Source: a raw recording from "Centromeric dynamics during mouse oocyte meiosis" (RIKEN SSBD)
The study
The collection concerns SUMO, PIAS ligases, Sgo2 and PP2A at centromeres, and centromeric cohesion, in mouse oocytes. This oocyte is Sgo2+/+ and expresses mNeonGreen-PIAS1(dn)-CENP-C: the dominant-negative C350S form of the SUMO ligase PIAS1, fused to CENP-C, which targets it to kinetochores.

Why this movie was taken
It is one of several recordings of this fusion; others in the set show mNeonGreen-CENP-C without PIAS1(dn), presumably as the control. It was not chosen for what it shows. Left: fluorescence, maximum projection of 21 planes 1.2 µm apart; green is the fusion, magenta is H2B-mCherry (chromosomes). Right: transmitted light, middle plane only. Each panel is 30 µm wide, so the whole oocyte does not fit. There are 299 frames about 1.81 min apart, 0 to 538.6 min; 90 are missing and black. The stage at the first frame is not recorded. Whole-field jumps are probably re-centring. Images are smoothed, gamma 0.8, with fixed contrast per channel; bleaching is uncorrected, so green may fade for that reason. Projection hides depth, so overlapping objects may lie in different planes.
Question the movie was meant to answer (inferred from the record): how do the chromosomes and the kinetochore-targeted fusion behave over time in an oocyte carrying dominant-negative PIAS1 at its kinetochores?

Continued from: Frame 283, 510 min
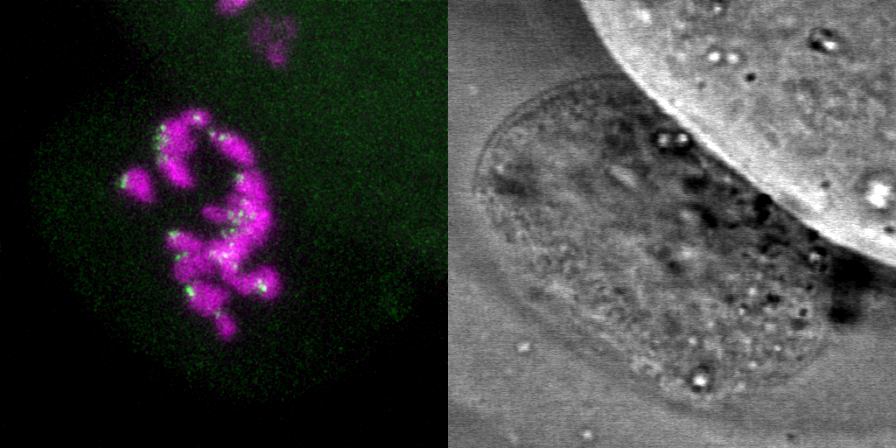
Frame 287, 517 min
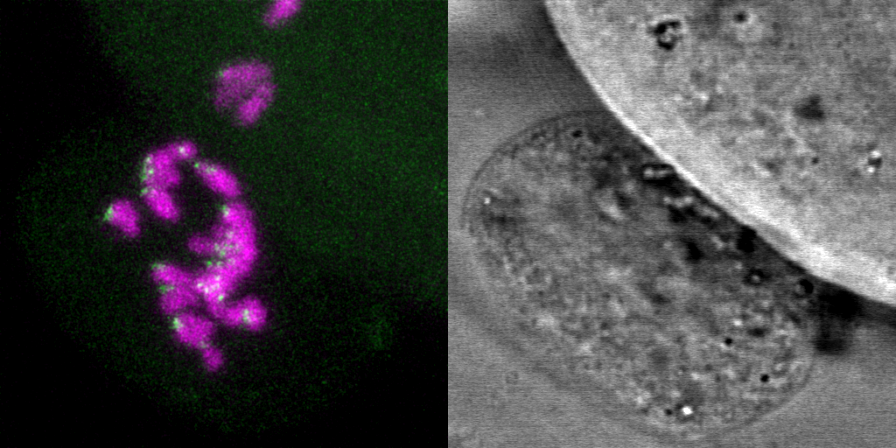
The oocyte's interior, chromosomes included, keeps moving without organising a plate, while the polar body stays essentially static. The faint chromosome body nearest the polar body, possibly the V-shaped dyad that was fading at 510 min, brightens by 511 min and shifts about 1.5 µm toward the polar body, so it has probably come back into the imaged depth. It looks bent and splayed at 515 min, then compact, lobed and about 4 µm across by 517 min. It shows no clear PIAS1(dn)-CENP-C focus, so neither kinetochore-led movement nor sister cohesion can be judged. Opening arms, tilting, or two overlapping chromosomes would all fit.

The oocyte's granules appear in a new pattern in almost every frame, whereas the polar body's largely recur when focus is similar. This supports cytoplasmic stirring or rotation of the oocyte as part of the motion, alongside any microtubule pulls. The polar body's dyads and paired foci hold their arrangement.

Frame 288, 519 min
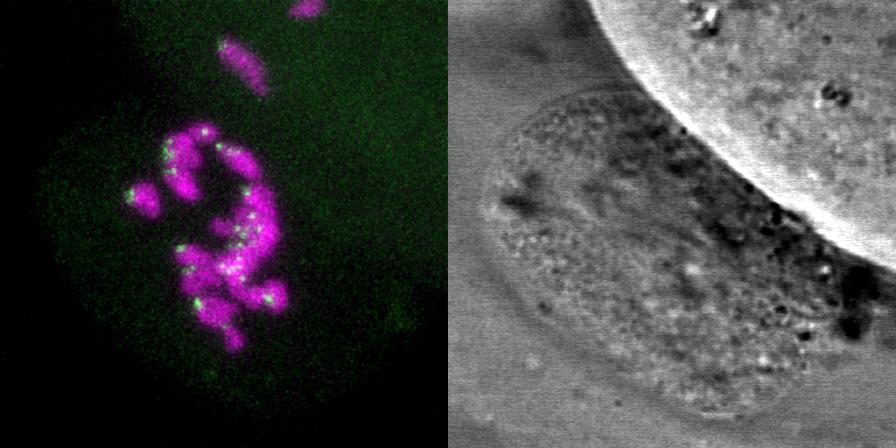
The oocyte's chromosomes are still being moved separately. The body nearest the polar body changes from a lobed shape about 4 µm across to a straight rod, roughly 4.5 µm long and under 2 µm wide, with a weak PIAS1(dn)-CENP-C signal at one end. Measured against the polar body's set, it shifts about 1.5 µm, mostly along the cortex and with that end toward the front, so a microtubule pull on its kinetochore is plausible. The next chromosome edges the other way, though the field edge cuts it off.

The rod could be a telocentric dyad turned edge-on with its arms superimposed, or what remains in view after an overlapping neighbour left the imaged depth. A lone chromatid is possible, but no separating sister appears.

Two granule groups in the oocyte seem to recur, moving only about 0.5–1.3 µm and not with the rod. Shared stirring therefore explains this step poorly, although the rod may lie in another plane. The polar body's dyads hold their arrangement.

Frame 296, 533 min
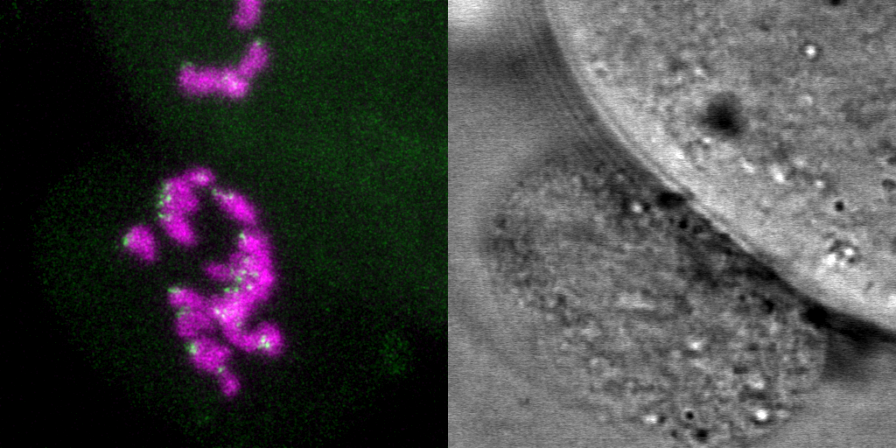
The oocyte's chromosomes are still being moved one by one, about 8 h after anaphase I, and no plate forms in view. The rod nearest the polar body swings round by about 80–90° by 526 min and moves about 3 µm away from the polar body's set, fastest between 521 and 524 min. Its weak PIAS1(dn)-CENP-C end stays on the far side, so a kinetochore-led pull is plausible for that step.

The rod shortens to just over 3 µm at 521 min, when a faint piece remains where its trailing end had been. The 519 min rod was therefore probably overlapping pieces, and a separating sister cannot be excluded.

By 533 min an L-shaped body occupies about the same place, with signal at both outer ends and possibly near the bend. A telocentric dyad should have foci only at its vertex, so two or more touching or overlapping chromosomes, or lone chromatids, fit better.

The polar body's outline fades with focus, but its cytoplasm and low diffuse fusion signal are unchanged since it lost integrity, and its dyads hold still.

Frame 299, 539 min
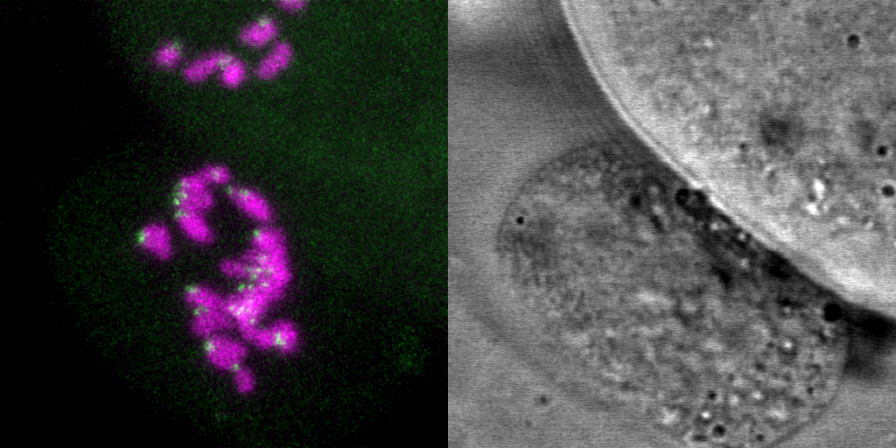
The oocyte's chromosomes are still separating and shifting by the last frame, more than 8 h after anaphase I, with no metaphase II plate in view. The L-shaped body breaks up: measured against the polar body's static set, its outer arm hardly moves but is now a free-standing rod, so it was probably several touching or overlapping chromosomes. The remainder is curved, with PIAS1(dn)-CENP-C between two lobes, as in a dyad with joined sister centromeres. A small body with a single apparent focus stands beyond it, either detached from the L or newly in the imaged depth, and could be a lone chromatid or an end-on dyad. Another moves roughly 1.5 µm toward the polar body, so the motion remains individual.

The polar body's dyads hold still. Its outline is crisp again, but its granular cytoplasm and halved diffuse fusion signal have not recovered, so it is probably a dead cell with a persisting boundary.

Overall, the oocyte passed anaphase I, but no stable alignment was seen. Widespread cohesion loss is not shown, and this movie alone cannot attribute the failure to PIAS1(dn).

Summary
In meiosis I, kinetochore microtubules pull linked homologs toward opposite poles until separase cuts arm cohesin; protected centromeric cohesin then keeps sisters joined for meiosis II. PIAS1(dn)-CENP-C marks the kinetochores. From 0 to 43 min the bivalents lie stretched in an increasingly orderly plate, with unaligned bodies beyond both sides. Anaphase I starts between 43 and 47 min; the homolog sets are about 17 µm apart by 52 min, as cytokinesis begins. The oocyte's set stays compact to 103 min, disperses by 137 min and partly gathers by 183 min, then leaves view. When several chromosomes return from about 320 min they are scattered, and they shift, meet and part until 539 min without a visible plate. Microtubule pulls probably move some, as at 441–450 and 495–504 min; shared flow or rotation contributes, especially near 390 min. The polar body's set clusters mostly by 233 min and then barely rearranges. At about 365 min the polar body abruptly turns granular and loses half its diffuse fusion signal for good, probably by losing membrane integrity.

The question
Partly. The fusion localises to kinetochores throughout, from bivalent ends (0 min) to later dyads. The oocyte completes anaphase I, but its visible chromosomes then stay unaligned for hours (333, 396, 488, 539 min). The rest of the set could lie on a plate outside the field. In the one mNeonGreen-CENP-C control recording that lasts long enough, dyads also scatter about 1.8 h after anaphase I, but they form a plate by about 2.5 h. Two other PIAS1(dn) oocytes keep chromosomes scattered for more than 7 h, many of them rods with fusion at one end, alongside a larger group. Misalignment therefore probably goes with the fusion, but one control cannot prove it. Partial loss of centromeric cohesion is plausible: some rods have about half the H2B signal of a V-shaped dyad (137 min), and bodies come apart (333, 342 min). It is not universal here, because V-shaped dyads keep foci at their vertex (396, 488 min). Overlap, depth and differing chromosome sizes prevent a count of lone chromatids.

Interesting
1. Chromosomes carrying the same fusion wander in the oocyte but stay nearly fixed in the polar body. After 365 min the polar body is probably dead, which would explain it, but its set was already almost still from about 275 min. It may lack dynamic microtubules, or its chromosomes may adhere to one another. Labelled tubulin, acute nocodazole and a viability dye would test this.

2. Kinetochore foci look about half as bright in the oocyte as in the polar body, although diffuse fusion is brighter in the oocyte. H2B is also about 1.6 times weaker there, so depth and motion probably explain much of the difference; crowding in the polar body adds to it. I have low confidence in any real difference in CENP-C binding. Depth-corrected quantification and FRAP would test it.

3. Anaphase I began while unaligned bodies were still visible near both poles (43 min). In normal mouse oocytes, rare misaligned bivalents do not block the first division (PMC3898714), so this need not be an effect of the fusion, although the fusion could also have weakened the checkpoint. Whole-spindle imaging with Mad2, comparing dead and active PIAS1 fusions, would help.

